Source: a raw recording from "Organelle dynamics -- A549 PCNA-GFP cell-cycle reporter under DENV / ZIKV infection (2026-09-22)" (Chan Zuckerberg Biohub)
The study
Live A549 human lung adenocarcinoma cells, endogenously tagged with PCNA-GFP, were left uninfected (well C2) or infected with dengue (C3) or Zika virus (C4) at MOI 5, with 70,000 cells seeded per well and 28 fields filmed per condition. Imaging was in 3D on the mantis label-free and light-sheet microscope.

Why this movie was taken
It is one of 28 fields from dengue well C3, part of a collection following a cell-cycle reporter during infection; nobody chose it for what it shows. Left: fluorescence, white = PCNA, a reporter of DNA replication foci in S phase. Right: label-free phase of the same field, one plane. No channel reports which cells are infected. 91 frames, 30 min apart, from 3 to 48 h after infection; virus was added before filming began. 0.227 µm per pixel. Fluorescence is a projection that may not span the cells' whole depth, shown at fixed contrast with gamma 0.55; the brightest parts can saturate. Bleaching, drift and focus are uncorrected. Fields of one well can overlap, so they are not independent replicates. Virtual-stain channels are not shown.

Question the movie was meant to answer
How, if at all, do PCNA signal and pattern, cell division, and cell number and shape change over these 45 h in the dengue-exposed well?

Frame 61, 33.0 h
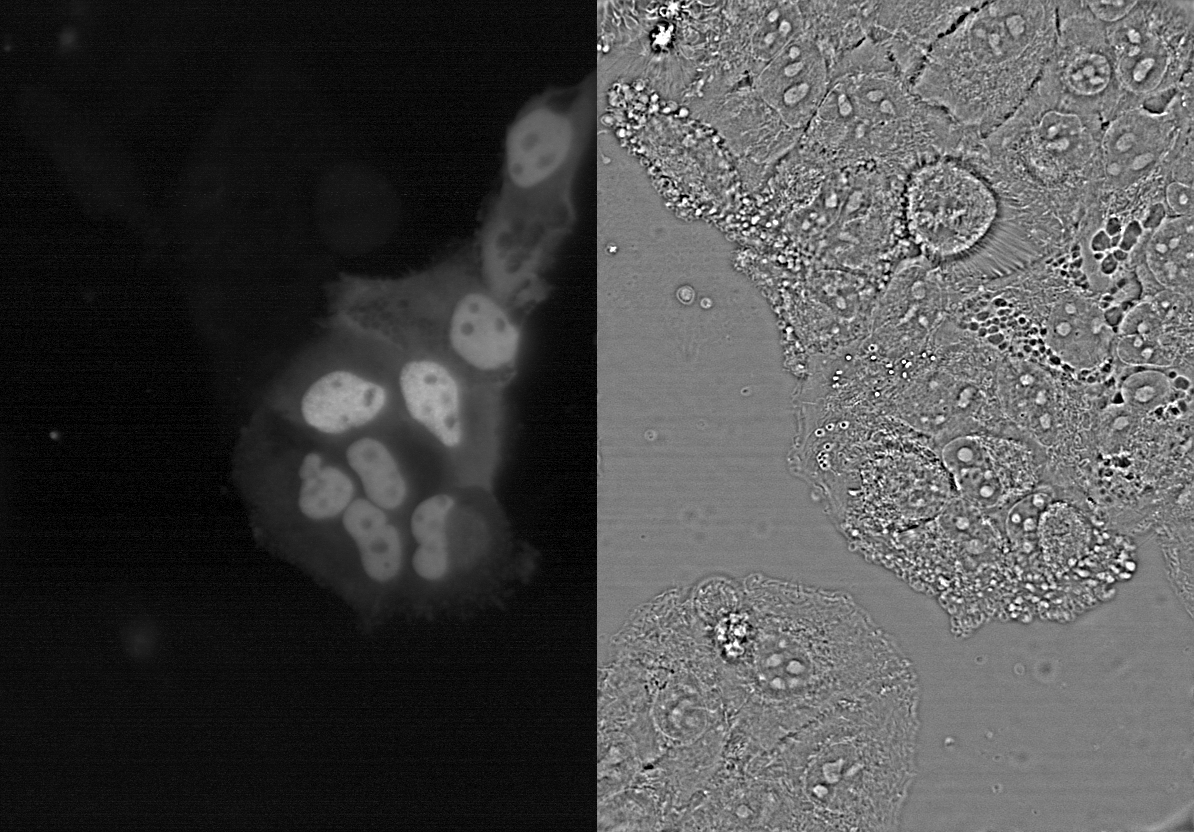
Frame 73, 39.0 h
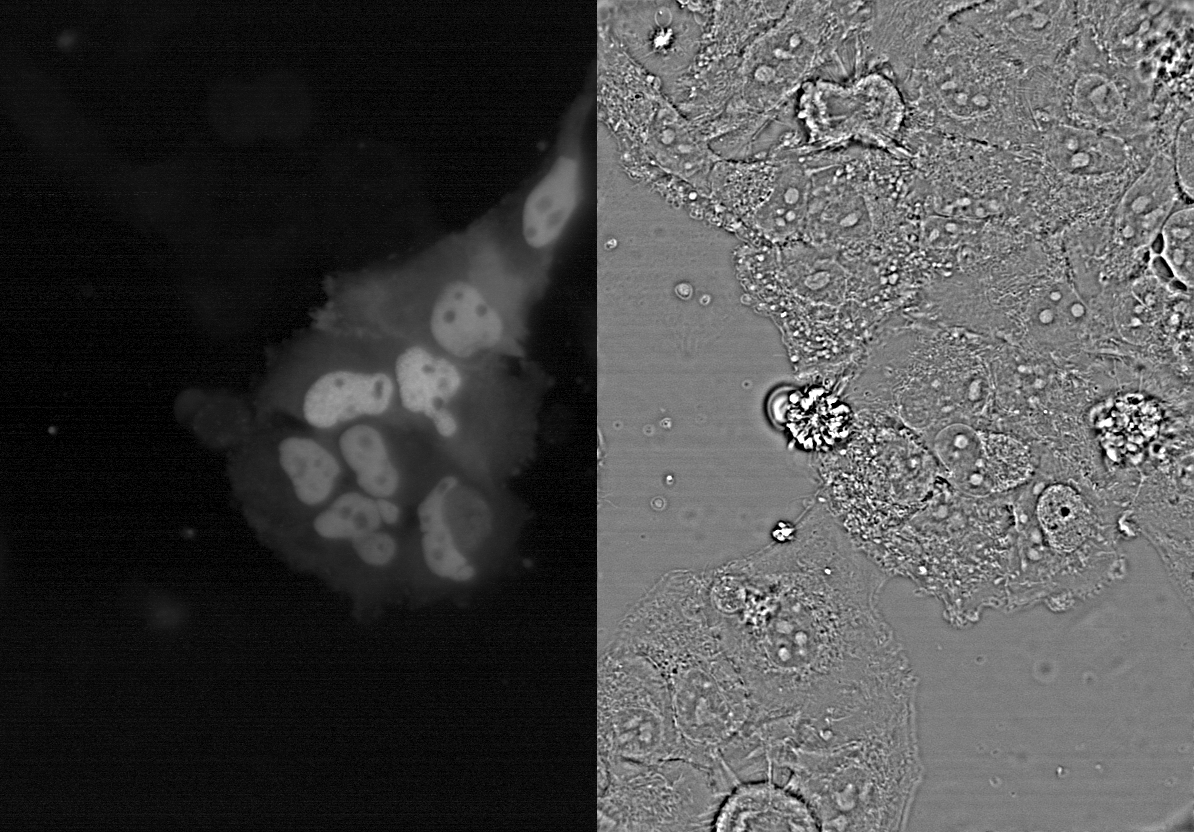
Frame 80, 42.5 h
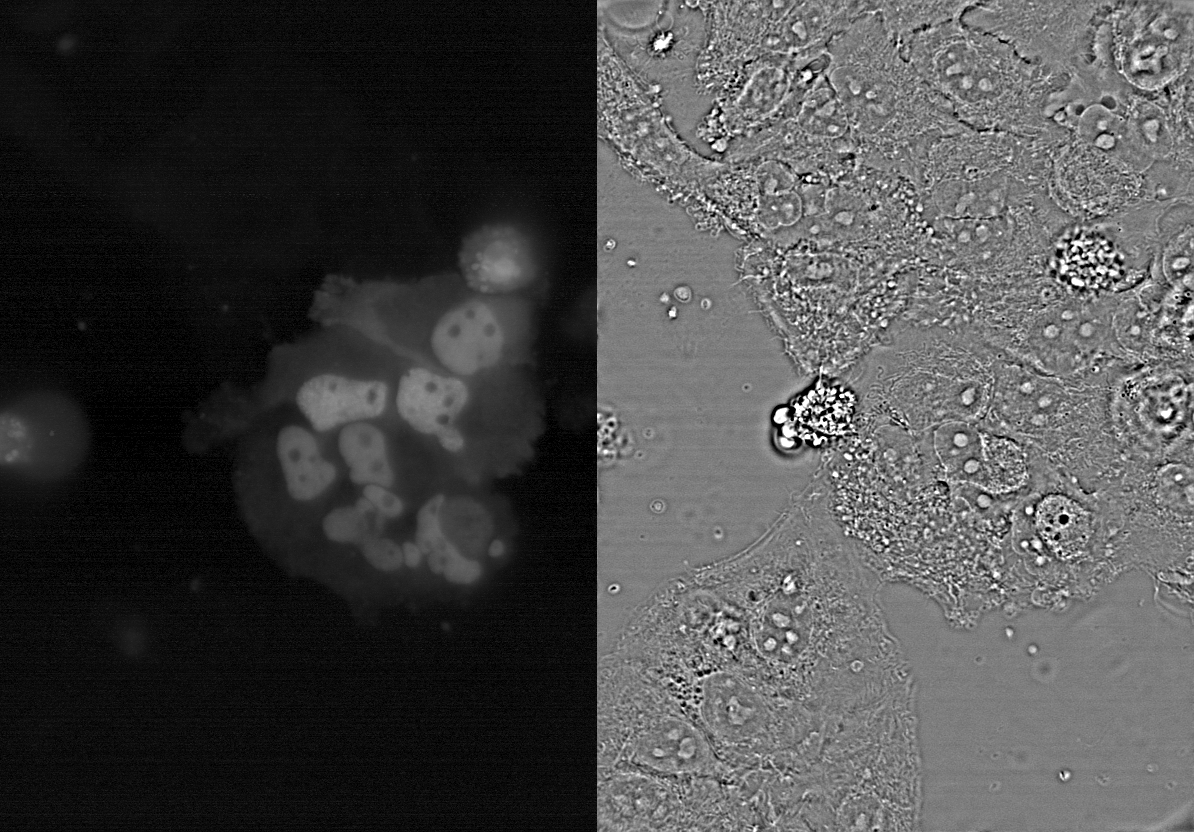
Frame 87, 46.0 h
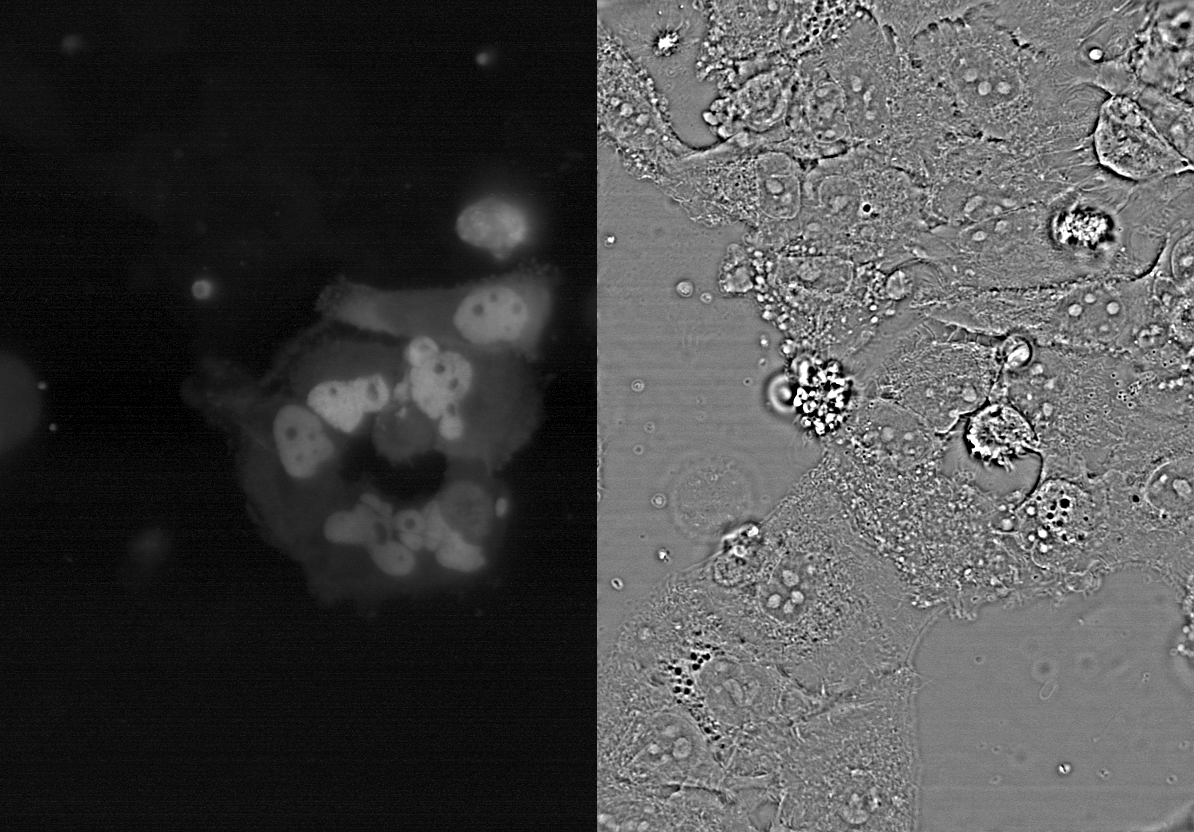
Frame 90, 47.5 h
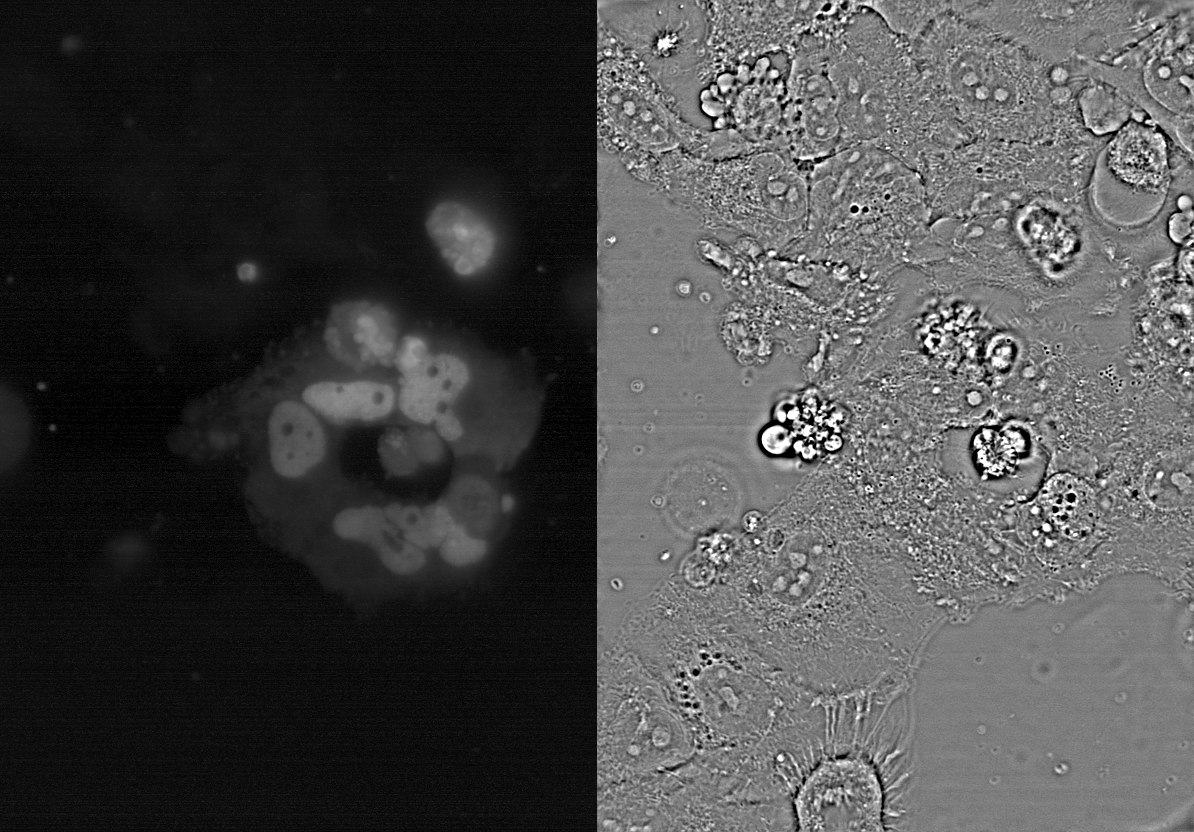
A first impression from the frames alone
Round body cupped by a crescent nucleus, with features of a cell-in-cell structure. Seen: from 28-29 h a sharply bounded round body presses the nucleus into a crescent. It has weak, even PCNA signal. In phase it resembles a round cell with a central dark spot at about 40-42.5 h, then fills with vacuoles by 45-46 h, while the host stays spread. Established: a crescent host nucleus around a round inner cell that later vacuolates is typical of entosis or corpse engulfment. Inference: no labelled cell is missing at its appearance, so any inner cell was unlabelled, from outside the field, or a large fragment. A swollen compartment or viral replication site is less favoured because the boundary is so sharp.

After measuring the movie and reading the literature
Body bending dengue-exposed nucleus forms in place
In one dengue-exposed lung cell, the round body that bends the nucleus into a crescent is probably not a swallowed cell: it condenses in place from grainy cytoplasm, as published flavivirus replication compartments do, although nothing here shows that this cell was infected.

What cannot be tested here comes first. No channel marks infection, ER or membrane, and the z-stack is not available. The one specificity test I could run went against a viral signature: with labels hidden, granular masses against the nucleus scored 3 of 36 dengue crops, 4 of 34 uninfected and 0 of 9 Zika. The sharp form is a single cell, absent from the other five movies.

In that cell the observation is right. A round body bends the nucleus into a crescent and stays to 48 h. Its proposed origin, a cell inside a cell, is not supported. From 19 to 24 h an oval of cytoplasm beside the nucleus already excludes PCNA-GFP (0.75 of nearby cytosol at 24 h) and looks diffusely granular. Between 26 and 28 h it compacts, moving about 3 um, into a finely granular ball of 129-170 um2 while the nucleus flattens and then cups it. No cell or corpse arrives in half-hourly frames and no inner nucleus is visible. Phase-dark spaces at 28.5-30 h surround nucleus and ball together, with none between them, whereas an entotic vacuole should isolate the inner cell. Dark vacuoles appear inside from 33.5 h and multiply. One of its three sisters builds a softer mass that indents its nucleus; the other two do not clearly.

I therefore hold in-place formation at about 88%. What the body is remains inference. The nearest paper, PMC8699624, describes Zika and dengue viroplasms of compacted ER beside a nucleus bent into a bean, dengue maturing by 48 h. Live ER imaging gives gradual convergence and 50-300 um2 (PMC10754076). This match supports a viral replication compartment at about 60%, lowered by the control crops. A non-viral aggregate is about 20%, cell-in-cell about 8%, a vacuolar mass about 8%, overlap or focus artefact about 4%.

Could the display create it? The fluorescence is a projection, so the ball's rise in GFP above nearby cytosol after 30 h can be thickness or a nucleus wrapped around it in depth; the upper sister's mass stays dark. The phase view is one plane, so edge sharpness can vary with focus, but focus cannot produce a 20-h nuclear indentation visible in both channels. Thirty-minute sampling could miss a fast entry, but not the earlier precursor patch.

The finding corrects an attractive misreading in one cell. If the favoured reading holds, the biology is already known, and only a label-free time course of one example is added.

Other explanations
1) Non-viral ER/Golgi/centrosomal or stress aggregate, about 20%. For: juxtanuclear position; milder granular masses in 4 of 34 uninfected crops; no infection marker. Against: 0 of 34 uninfected crops showed a sharp ball, but with only 1 of 36 in dengue this does not discriminate. 2) Entosis or corpse engulfment, about 8%. For: crescent nucleus, round outline, later vacuolation, GFP differing from cytosol. Against: precursor patch for 4-9 h, no arrival seen, no inner nucleus, no gap between body and nucleus. One phase plane and 30-min sampling do not formally exclude it, and I had no clear cell-in-cell event as positive control. 3) Vacuole, autolysosome or lipid mass, about 8%. For: dark vacuoles from 33.5 h; an uninfected cell in C_2_0046 has a coarse vesicle cluster by its nucleus. Against: finely granular and solid for hours first. 4) Cell lying above or below, or focus artefact, about 4%. Against: sharp in the same phase plane as the nucleus, deforms it, and stays with it for 20 h. C_3_0056 has a horseshoe nucleus near out-of-focus dying debris.

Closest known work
PMC8699624 (opened, passages) is nearest: ZIKV, and DENV2 by 48 h, form a compact toroidal or spherical ER viroplasm beside a concave bean-like nucleus. Same: place, shape, nuclear indentation, time scale. Differs: SNB19 cells with immunostaining; here A549, no markers, time-lapse, sharper edge and late vacuoles. What would be left as new is only a label-free time course of one probable example. PMC10754076 (opened, passages): ER clusters converge into 50-300 um2 perinuclear compartments, live for ZIKV, DENV also stated. PMC9640912 (opened, passages): perinuclear ER signal rises live in DENV-infected U2OS. PMC13517270 (opened, passages): ZIKV NS3 alone makes a spherical juxtanuclear ER compartment. PMC8435300 (opened, passages): EM of ZIKV factories, one type with vacuole-like compartments. PMC10766649 (opened, passages): SUN2 and cytoskeleton in flavivirus replication; no nuclear-shape result in passages read. PMC10907354 (opened, passages): entosis criteria, crescent host nucleus plus an inner cell with its own nucleus in a vacuole; only the crescent is clearly met here.

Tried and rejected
Earlier claim that milder granular masses separate infected from control fields: withdrawn, since label-hidden scoring gave 3/36 dengue, 4/34 uninfected, 0/9 Zika; the earlier unblinded impressions are not used as support. Cytosol ring reference fell on thin edge or background; replaced by hand-placed boxes, limited by cell thickness. Late nuclear area and solidity rejected because nuclei merged or fragmented. Sister-cell GFP boxes inconclusive from nuclear blur. C_3_0056 horseshoe nucleus not counted as a repeat (no compact ball). Not run: z-stack membrane check, any stain, and a cell-in-cell positive control (none found). C_3_0094, C_3_0216 and C_2_0095 were not opened (limit of five).

